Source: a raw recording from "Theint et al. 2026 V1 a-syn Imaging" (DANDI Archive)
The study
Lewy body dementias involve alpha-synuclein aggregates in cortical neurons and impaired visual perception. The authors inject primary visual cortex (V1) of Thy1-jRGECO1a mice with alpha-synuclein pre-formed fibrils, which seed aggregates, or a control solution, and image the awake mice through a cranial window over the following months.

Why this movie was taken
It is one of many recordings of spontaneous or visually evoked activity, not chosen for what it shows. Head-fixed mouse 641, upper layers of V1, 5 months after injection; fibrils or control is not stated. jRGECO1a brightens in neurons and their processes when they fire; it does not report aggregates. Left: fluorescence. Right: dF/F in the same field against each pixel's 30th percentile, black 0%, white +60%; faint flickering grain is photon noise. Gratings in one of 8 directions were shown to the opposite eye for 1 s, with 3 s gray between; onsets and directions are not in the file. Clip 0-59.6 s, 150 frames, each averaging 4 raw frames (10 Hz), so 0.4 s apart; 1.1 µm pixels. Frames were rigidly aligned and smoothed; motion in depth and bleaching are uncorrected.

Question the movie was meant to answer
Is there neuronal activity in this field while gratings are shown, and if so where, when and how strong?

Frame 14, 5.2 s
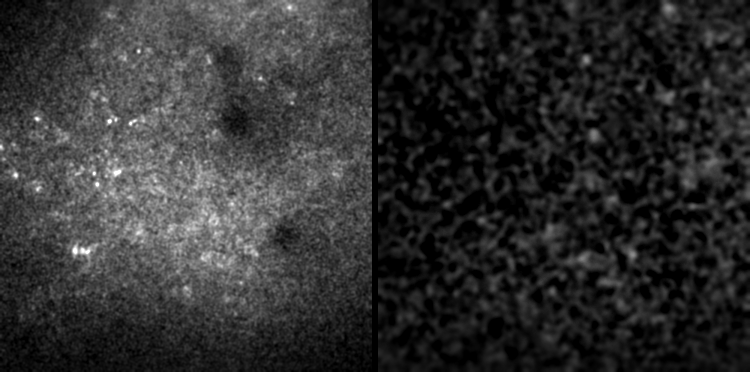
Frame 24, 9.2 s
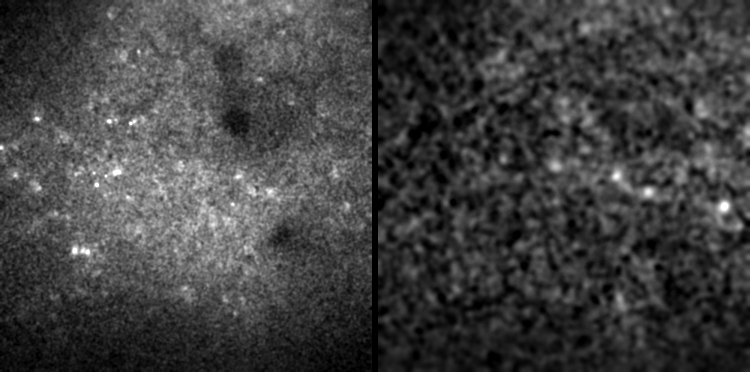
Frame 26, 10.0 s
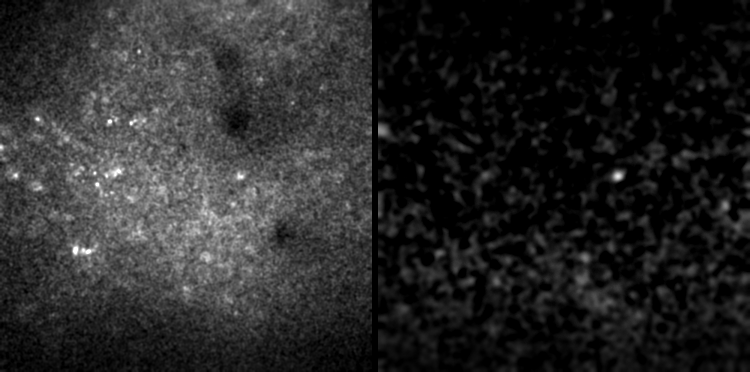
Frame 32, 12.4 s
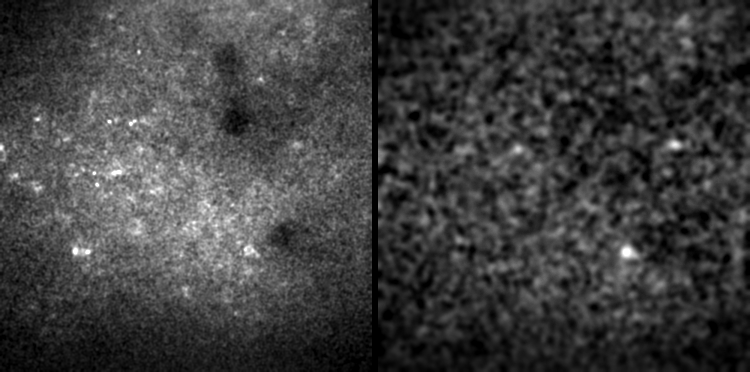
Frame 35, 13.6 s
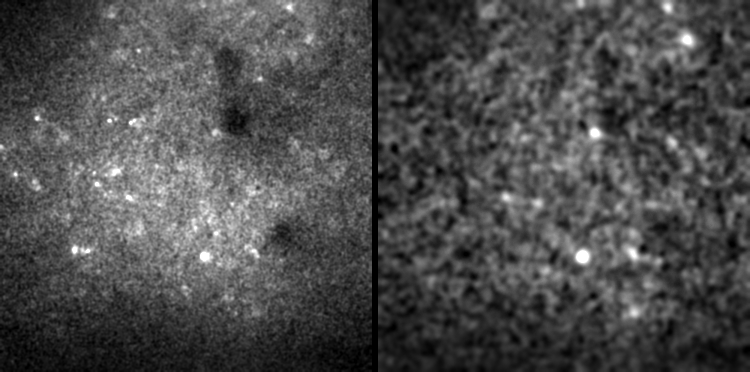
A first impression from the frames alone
Individual sites appear to repeat about 32 s apart, the length of one pass through eight directions. Seen: the source beside the upper gap is at the same place at 5.2 (weak), 13.2-13.6, 25.2-25.6, 37.2 (weak), 45.2-45.6 and 57.6 s. These form three pairs 32 s apart (5.2/37.2, 13.2/45.2, 25.6/57.6). Other pairs are near this lag: lower-gap source 1.6/33.2 s, upper-field source 17.2/49.6 s, and a faint between-gaps spot at 41.6 s where the middle source fired at 9.2 s. From the protocol: 8 directions x 4 s = 32 s. Inference: directions may have been shown in a fixed repeating order, so tuning could be partly recovered without stimulus logs. The notes describe only the 4 s rhythm. Caveats: the pairs were picked after the fact, weak events count, the lower-gap source also fired at 13.2 s without a noted partner at 45.2 s, and activity beside the upper gap at 54.0 s may not fit.

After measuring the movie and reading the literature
Visual responses repeat every 32 seconds
While a mouse watched moving stripes in eight directions, many of the same spots of visual cortex lit up again 32 seconds later, as expected if the directions were always shown in one order; three other mice show it too (one only weakly), and two black-screen recordings do not.

The decisive tests, a stimulus log and the longer raw recordings, were not available. What follows rests on less than two passes per clip.

A visual-cortex neuron that prefers one stripe direction should fire whenever that direction returns. Eight directions at 4 s each, in unchanging order, return after 32 s. The first reader saw hints of this by eye, and the pixels bear it out.

The site beside the upper vessel shadow fires at 5.2, 13.2, 25.2, 37.2, 45.2 and 57.6 s: three pairs 32 s apart. Its self-correlation is 0.68 at 32.0 s, -0.01 at 28 s and 0.13 at 36 s; the three other named sites also favour 32 s. One strong lower-gap event, at 13.2 s, has no partner. Choosing pairs by eye is weak evidence, so I detected 65 sites automatically: 35 favour 32 s over both neighbours, where about a third would by chance, and 30 do not. Across whole patterns, similarity is +0.35 eight cycles apart and about -0.25 at seven or nine (p=0.0002).

All three other mice viewing gratings exceed chance on the same test (p=0.008, 0.0004, 0.0048); neither black-screen movie does, at any window phase (0 of 20). Two mice, 641 and 458, are strong under all controls. Mice 969 and 432 are borderline after nuisance regression (p=0.037, 0.051), and in 432 a 44 s lag is as good as 32 s. When sites were chosen only from the first pass, one control reached p=0.079, close to the weakest grating movie at 0.069.

Could processing have produced it? Averaging four raw frames makes 4 s exactly ten frames, which limits timing to 0.4 s but cannot favour eight cycles over seven; the control movies were processed the same way. I used the fluorescence panel, not the thresholded dF/F panel. Frames are not copies, and regression of shift, sharpness and brightness leaves the main result (p=0.0004), although in mouse 969 sharpness itself favours 32 s. The 60 s excerpt is the chief limit.

Seen: a 32 s repeat during gratings. Inferred: that direction is what repeats, in a fixed order. I could not establish the order or whether mice share it.

The source paper could not be opened, and the record does not state the order. PMC8397766 already presents gratings in order on every repeat. This is therefore a property of the experiment plus known tuning, not new biology and not about alpha-synuclein. Its use is practical: grouping trials without logs, and noting that in a fixed order direction is confounded with the preceding stimulus.

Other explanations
1. Order reshuffled on each pass. About 4%. It predicts lag 8 little above lags 7 and 9; seen +0.35 vs -0.25/-0.26. Against actual second-pass reshuffles p=0.0004 and 0.0002 (mice 641, 458), but only 0.037 and 0.051 in 969 and 432. A seeded shuffle reused every pass counts as a fixed order.
2. Only the 4 s rhythm, with pairs chosen by eye. About 2%. The untuned response was subtracted and lags 7 and 9 are negative. For it: secondary peaks exist at 12, 20 and 44 s.
3. Motion, focus, bleaching, copied frames. About 2%. Residual shift at most 0.18 px sd; main-movie sharpness and brightness do not single out 32 s (28/32/36 s: 0.39/0.31/0.20 and 0.38/0.21/0.16); frames are not copies. Against dismissing it: in mouse 969 sharpness (0.05/0.34/0.24) and brightness (0.23/0.38/0.26) do favour 32 s, so part of that weak effect may be shared. Depth motion is uncorrected.
4. Slow internal rhythm near 32 s. About 2%. Absent in 2 of 2 black-screen movies, but those are 1 and 3 months after injection, not 5.

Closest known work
Nearest, PMC8397766 (passages opened; Nat Commun 2021, V1 two-photon): 12 grating directions presented in order, 2 s on and 4 s gray, 8 repeats. Same: fixed-order gratings and stable V1 grating responses. Differs: 12 directions, GCaMP6s, order stated by the authors. Left as new: only that this dataset's order appears fixed, inferred from the pixels.
PMC10849505 (passages opened): repeated ABCD grating sequences in mouse V1 layer 2/3, with vector similarity measured against trial interval. Same: repeated sequence, similar analysis. Differs: 250 ms elements, known order, a learning question.
PMC8643497 (search listing only): cortical circuit dysfunction in an alpha-synuclein seeding mouse model; not opened.
PMC6181368 (search listing only): Thy1-jRGECO1a mice; not opened.

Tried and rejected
Recovery of the direction order: best-fitting orders carried over to held-out mice with r 0.51-0.70, but this is confounded by the common lag profile and other orders fit nearly as well (0.563 vs 0.596); no order is claimed. Cross-mouse slot matching was indecisive. First-pass preferred slot predicted the second-pass best slot in only 0.22, 0.18, 0.23 and 0.23 of sites (chance 0.14, 0.14, 0.14, 0.17). An onset periodogram did not show a clean 4 s rhythm. Global brightness does not single out 32 s in the main movie. The control ranks in a check were affected by slow drift, so they were redone after detrending.

